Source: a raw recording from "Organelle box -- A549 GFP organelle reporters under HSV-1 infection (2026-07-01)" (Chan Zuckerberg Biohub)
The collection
Live A549 human lung adenocarcinoma cells, each well carrying one GFP-tagged organelle marker, are filmed uninfected or infected with mCherry-tagged herpes simplex virus 1 (HSV-1) at MOI 3, on a spinning-disk confocal. For this marker there are 9 uninfected fields (A1) and 16 infected fields (B1).

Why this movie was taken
It is an uninfected control for the infected NPM1 fields. Top left: GFP-NPM1, a nucleolus marker, as a maximum projection that may not span the cells' whole depth. Top right: label-free phase, one plane. Bottom left: the mCherry channel, one plane, which reports virus in infected wells; no virus was added here. Bottom right: Hoechst (DNA), one plane. Seven frames, at 0, 3, 6, 9, 12, 15 and 18 h after virus was added to the infected wells; 0.351 µm per pixel. Cells can move, divide or detach unseen between frames. Contrast is fixed, gamma 0.7, and the brightest parts can saturate; bleaching, drift and focus are uncorrected. Fields of one well may overlap and are not independent replicates. The recording was not chosen for any event.

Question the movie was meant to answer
Without virus, what do the NPM1 signal, nuclei, cell shape and cell number do over 18 h, as a baseline for the infected fields?

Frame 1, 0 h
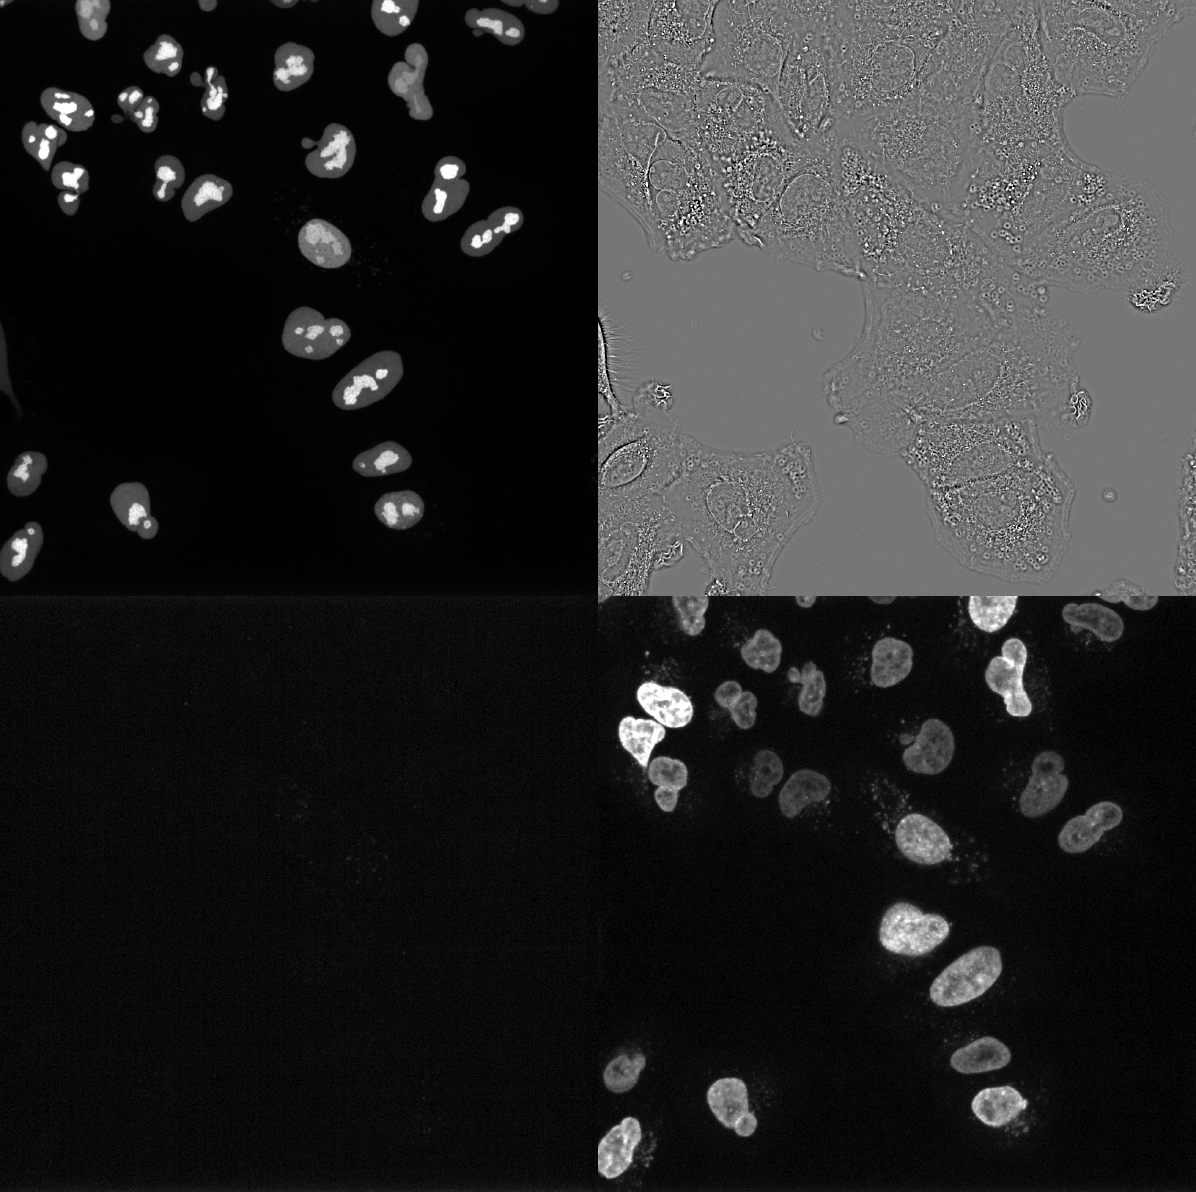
These A549 cells are an epithelial-type line growing as a flat, incomplete sheet, with about 30% of the field still open substrate. NPM1 is an abundant nucleolar protein that helps assemble and export ribosomal subunits. It concentrates in the nucleolus's outer granular component by phase separation with RNA and other proteins (PMC5827731), while exchanging with a nucleoplasmic pool. Other work shows that it disperses when nucleoli disassemble in mitosis or under some stresses, and that HSV-1 redistributes it (PMC3019417). This well provides the virus-free baseline.

At 0 h most cells are in interphase with assembled nucleoli: GFP-NPM1 fills one to several compact, often irregular bodies, typically at least five times brighter than the nucleoplasm. Two nuclei differ, a central one and a lobed one near the top, whose nucleoli are only about twice as bright as their nucleoplasm, so partitioning already varies without infection. Many nuclei are lobed or carry small buds, so irregular nuclei cannot by themselves indicate virus. At the left edge, a partly visible cell has diffuse GFP and retraction fibres; it may be rounding for mitosis.

The mCherry channel is nearly dark. Its faint perinuclear specks recur in the GFP and Hoechst channels, which suggests autofluorescent lysosomes rather than virus.

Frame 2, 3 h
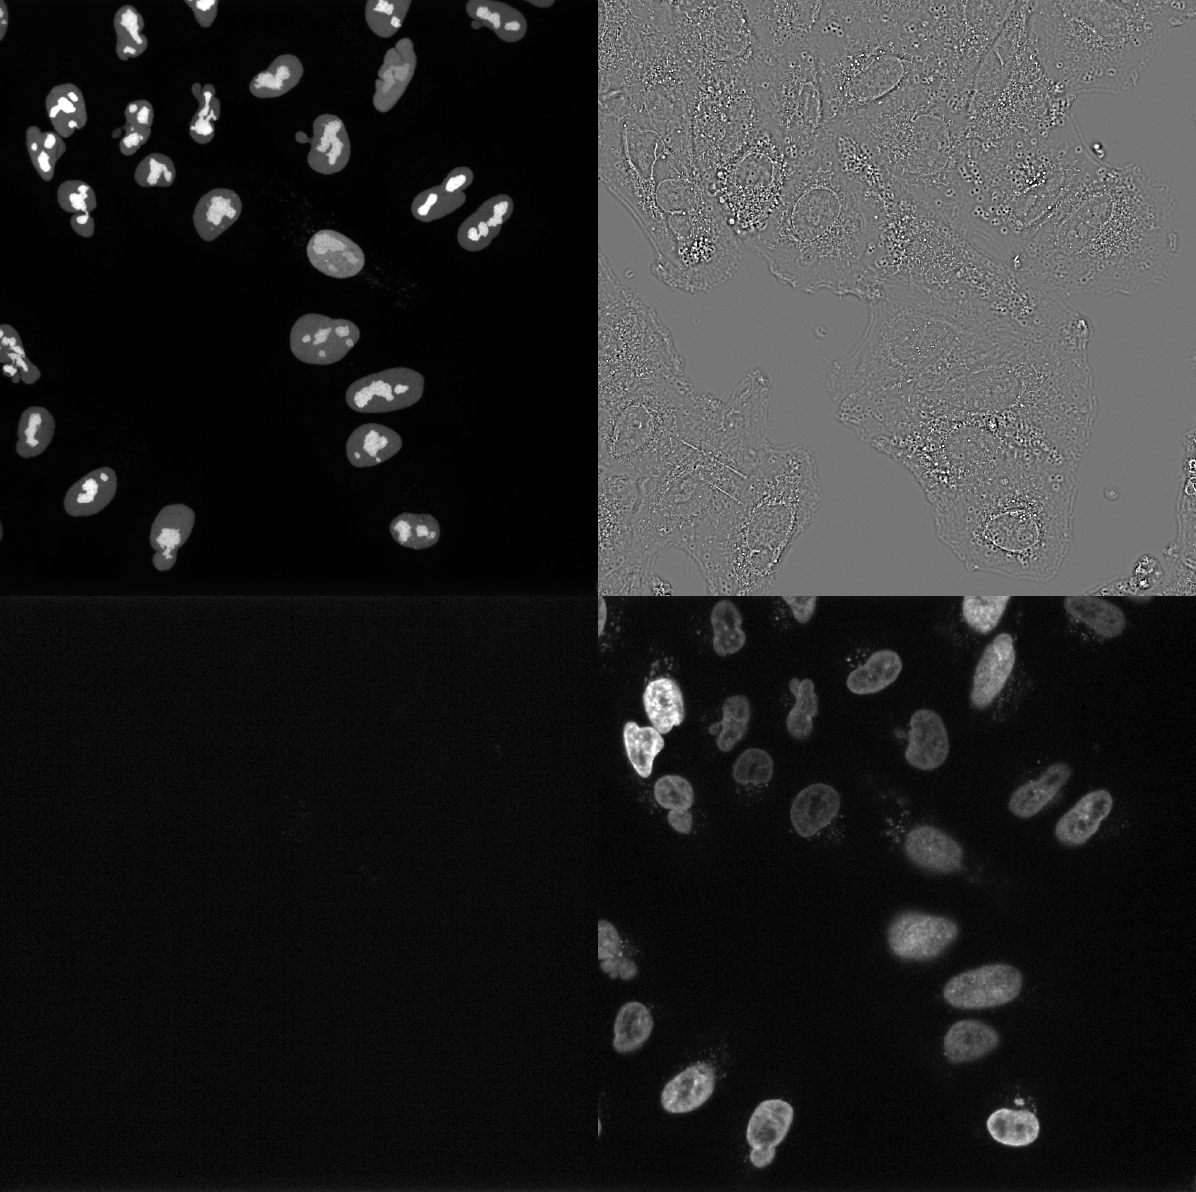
Over these 3 h the interphase cells crawled and spread while keeping their nucleoli assembled. The lower-left group advanced into open substrate, one nucleus travelling roughly 32 µm and its neighbours about 15 µm, and open area fell from about 30% to 23% of the field. Many nucleolar patterns can still be matched cell by cell: the arc in the large oval nucleus, the scattered small bodies above it, and the central cell's weak contrast. NPM1 molecules exchange quickly in other work, so this fits a stable condensate with mobile contents.

Nuclei deform more readily: the far-right nucleus lost its deep waist, and the lobed one near the top became elongated, while its nucleolus kept the same two-fold contrast. Cytoskeletal forces during migration probably reshape them. In the lower-left budded nucleus, the two NPM1 bodies seen at 0 h are now joined through the neck, so that bud is continuous with the main nucleus.

Where the diffuse-GFP cell stood at the left edge, a flat cell now has a lobed nucleus with several nucleoli. This fits mitotic exit, but another cell could have entered. mCherry remains dark; softer Hoechst texture in central nuclei probably reflects focus.

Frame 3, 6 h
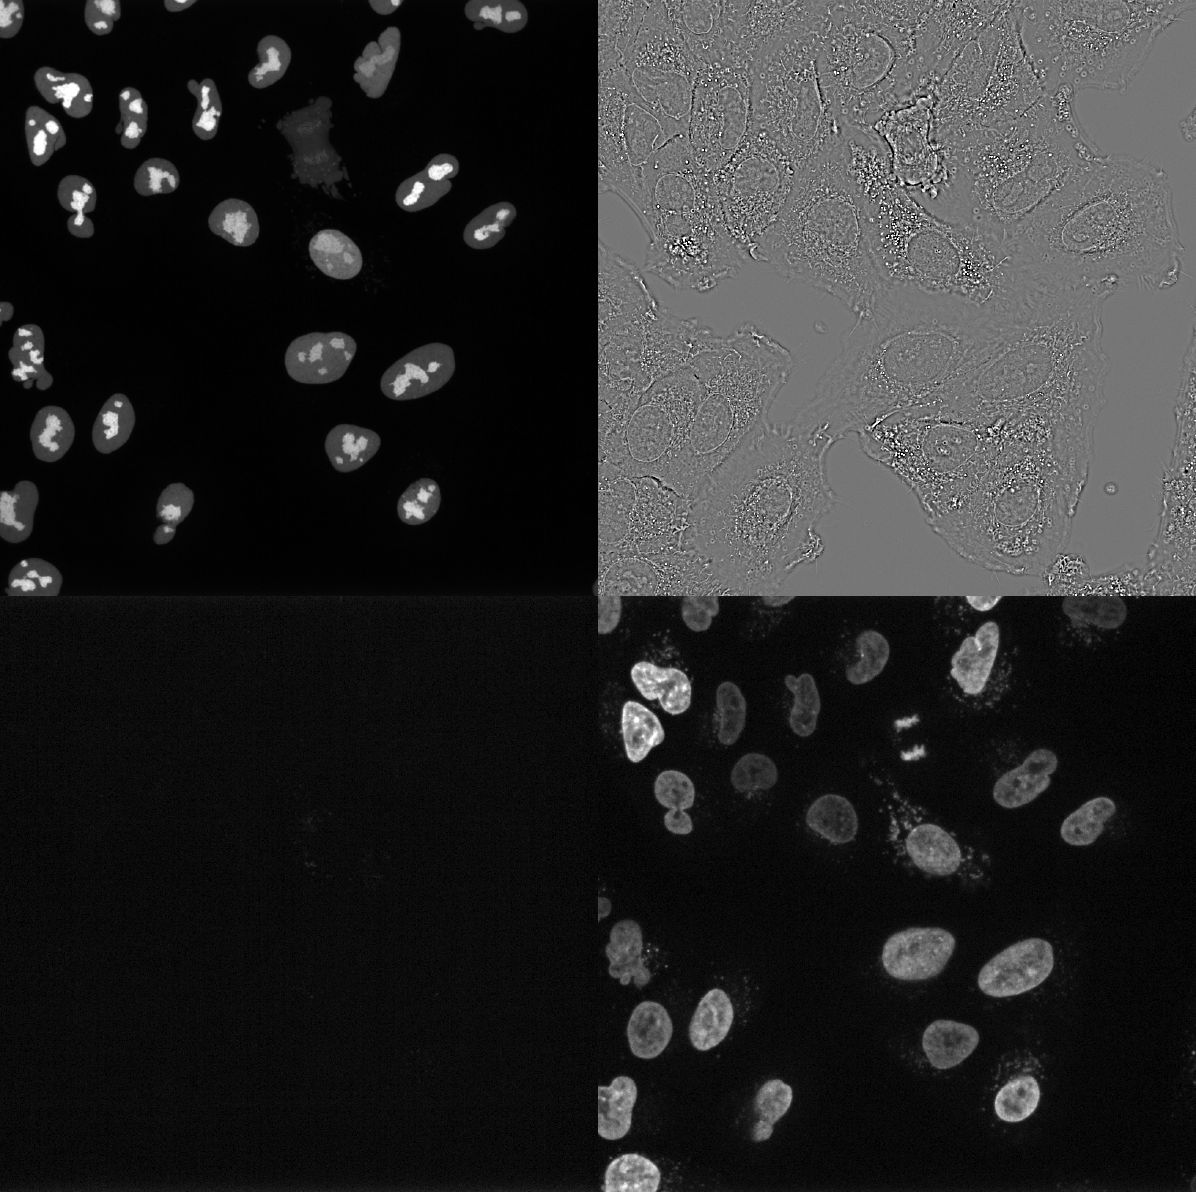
One cell in the upper centre is now in anaphase: Hoechst shows two compact chromosome plates about 12 µm apart, and the cell has drawn in, with a sharp phase outline. It is probably the cell whose budded nucleus stood there at 3 h. Its NPM1 has left the nucleoli and spread dimly through the cytoplasm, with slightly stronger bands at the plates. In other work, mitotic kinases stop rRNA transcription and phosphorylate NPM1 as nucleoli disassemble (PMC5827731), while some NPM1 coats the chromosomes (PMC4032110). So an uninfected cell can lose all nucleolar NPM1, and condensed DNA identifies the cause here as mitosis.

The interphase nucleoli persist as their cells migrate, and further cells have entered at the lower left. In the lower-left budded nucleus, the NPM1 body that spanned the neck at 3 h is again two pieces, as at 0 h, so the join through the neck was temporary; a change in neck width or nuclear orientation could part them. The far-right nucleus is notched again, so such deformation is reversible. Sharper central Hoechst texture supports the earlier focus explanation; mCherry stays nearly dark.

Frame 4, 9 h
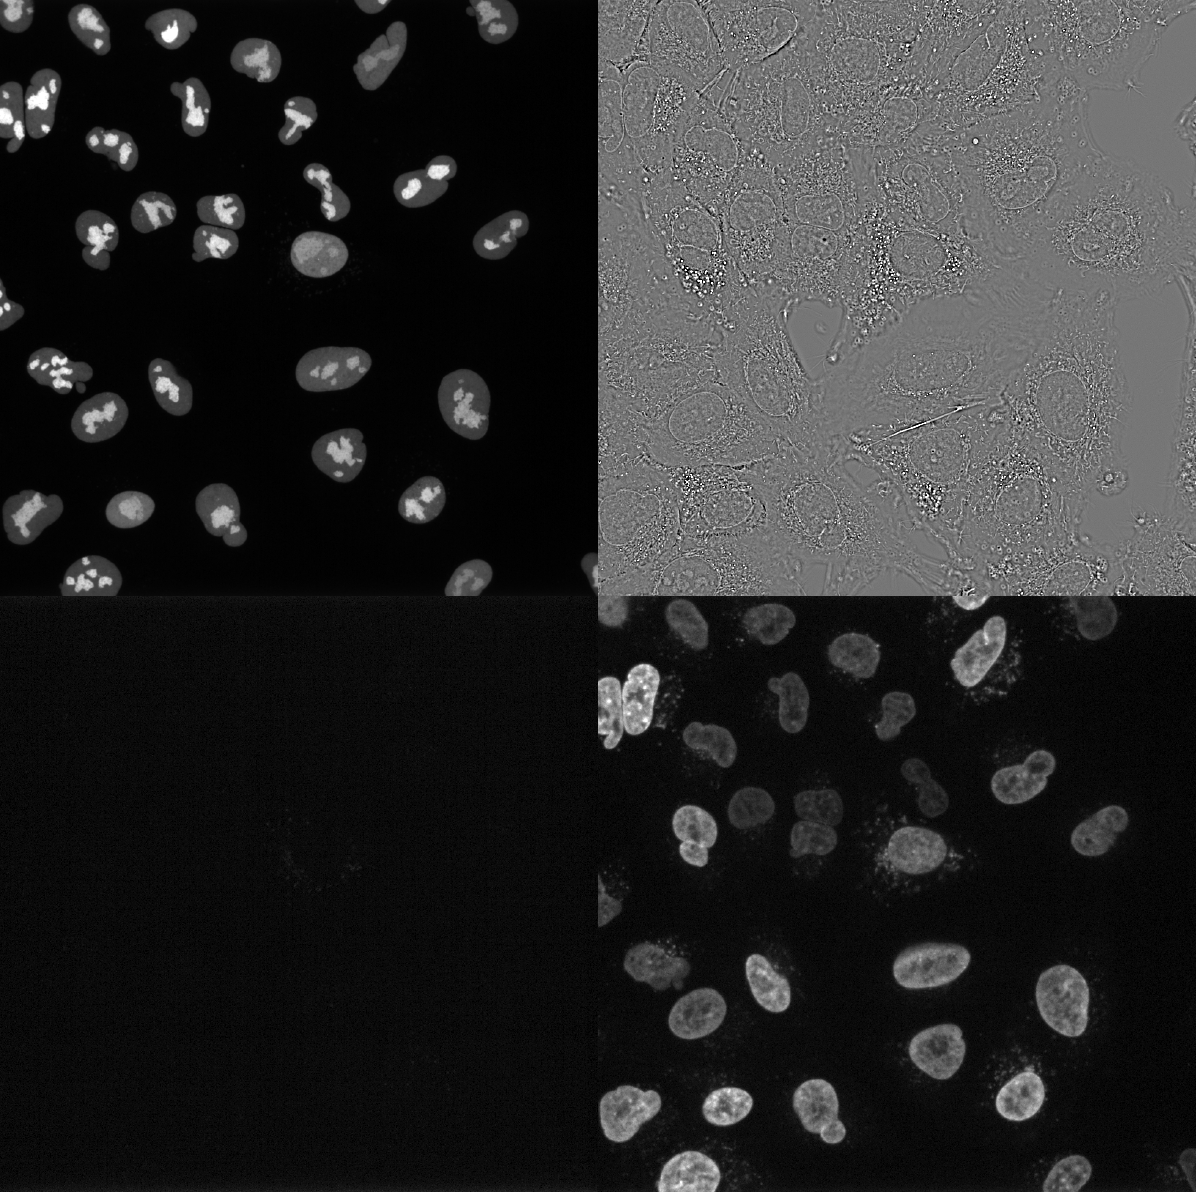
The anaphase cell has probably finished dividing and rebuilt its nucleoli: two smaller, lobed nuclei now lie about 28 µm apart around its former position, both with decondensed DNA and bright, compact NPM1. In other work, NPM1 returns to nucleoli as cells enter G1 and rRNA transcription restarts, so uninfected cells can reverse a complete loss within 3 h.

A second division probably passed unseen. Left of the weak-contrast cell, one round nucleus has been replaced by two smaller, closely apposed ones, each with assembled nucleoli, as expected of new sisters; inward migration or a binucleate cell remains possible.

The lower-left cells advanced and largely closed the gap toward the central group, leaving a small opening. A further weak-contrast nucleus, its nucleolus about twice as bright as its nucleoplasm, has appeared among them, probably by immigration. Division and immigration both add nuclei to this field. In the upper-left dumbbell nucleus, NPM1 has mostly withdrawn from the smaller lobe, while the central weak-contrast cell stays little changed through 9 h, suggesting a stable cell-specific state. mCherry remains nearly dark.

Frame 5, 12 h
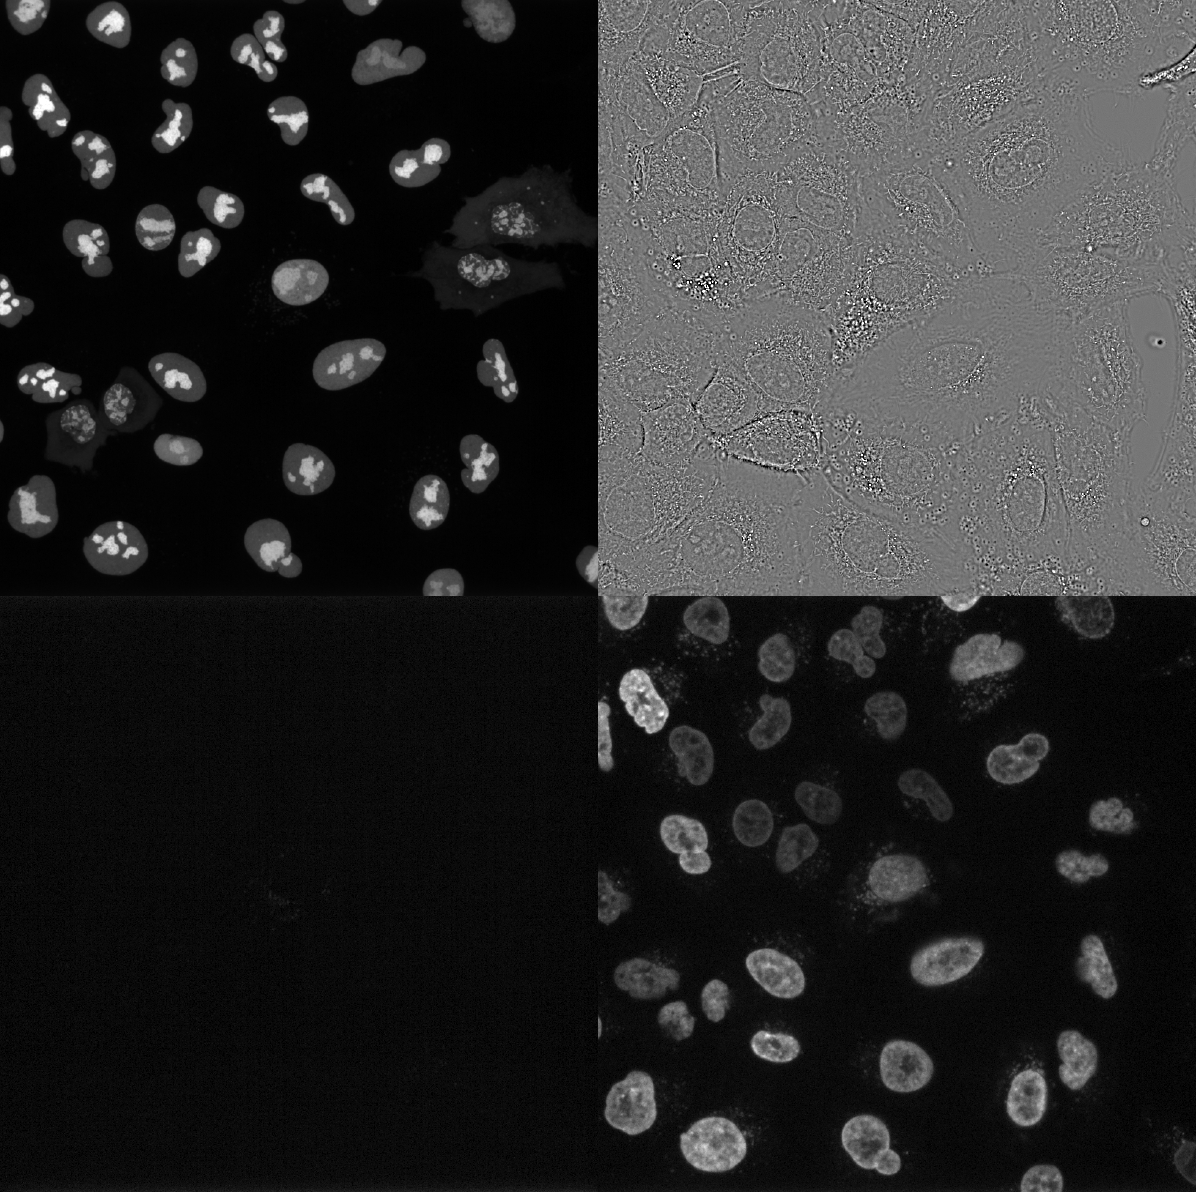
Cells are now caught on both sides of mitosis. Two sister pairs, one at the right and one at the lower left, are rebuilding nucleoli, the step missed between 6 and 9 h. Each pair replaces one interphase nucleus, and Hoechst shows small, lumpy, partly decondensed daughters. NPM1 forms many small intranuclear patches, probably prenucleolar bodies and nascent nucleoli. Some NPM1 remains in the cytoplasm, outlining spread cells, so respreading precedes full NPM1 recovery. Cytoplasmic specks in the right pair resemble nucleolus-derived foci, which hold NPM1 into G1 in other cells (PMC3347620).

At the top right edge, a nucleus appears to be entering mitosis: its nucleolar contrast has fallen from nearly four-fold to under two-fold, NPM1 spreads through a still-bounded nucleus, and Hoechst is patchier with a bright rim, as in prophase. Nucleolar loss can therefore begin before NPM1 reaches the cytoplasm.

Two more divisions probably passed unseen: two smaller nuclei with compact nucleoli replace the large right-hand nucleus, and two replace a single one near the top, one daughter carrying a bud. The closely apposed 9 h pair has separated, favouring sisters.

The central opening has closed, while the central weak-contrast nucleus persists. Below the lower-left pair, the other weak-contrast cell has drawn in with an intact nucleus, perhaps before mitosis. mCherry remains nearly dark.

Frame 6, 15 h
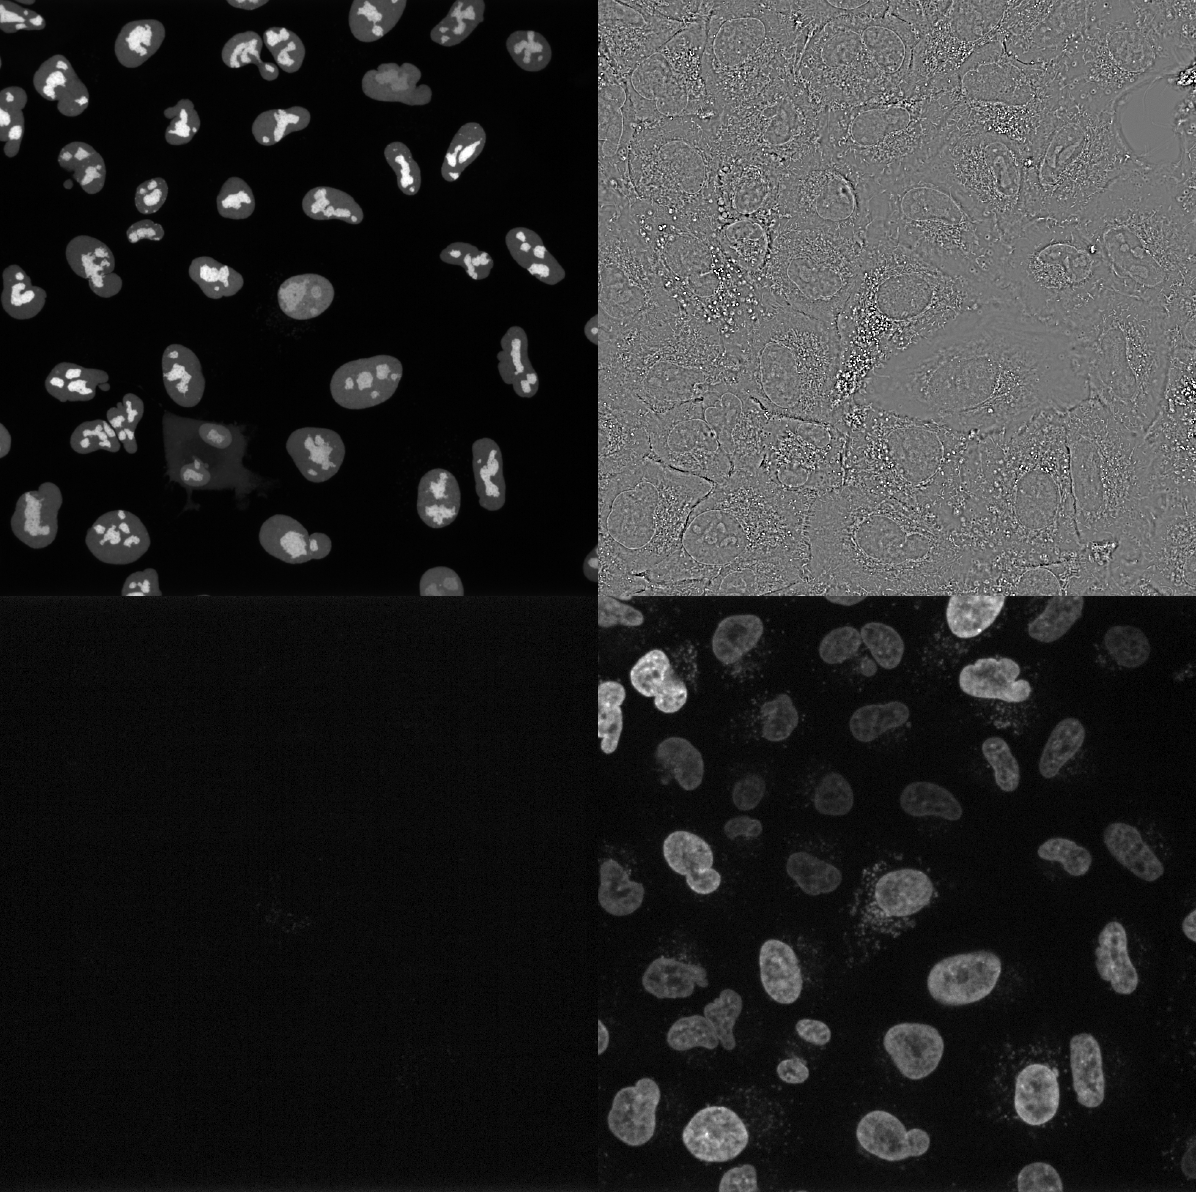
Both sister pairs caught leaving mitosis at 12 h have finished rebuilding their nucleoli: the scattered NPM1 patches have given way to fewer, brighter bodies, and the cytoplasm has cleared. Coalescence of condensates and renewed nuclear import probably both contribute, taking no more than 3 h. Two nuclei with ordinary four-fold nucleolar contrast now stand where the top-right nucleus had nearly lost its nucleoli at 12 h, supporting the prophase reading and showing that a whole division can fit within one interval.

The drawn-in weak-contrast cell below the lower-left pair has now probably divided, supporting the suspicion that it was about to enter mitosis. Two small nuclei about 16 µm apart sit within one flat, NPM1-lit outline. Their nucleoli are already compact while cytoplasmic NPM1 remains, so assembly precedes full nuclear return; whether cytokinesis is complete is not resolved.

Two small nuclei have also replaced the round one in the left-centre group, and two elongated nuclei the budded one at the upper right. Unseen divisions are likely, though immigration could explain the latter.

The sheet has closed most of the gap along the right edge. The central weak-contrast nucleus persists, and mCherry stays nearly dark.

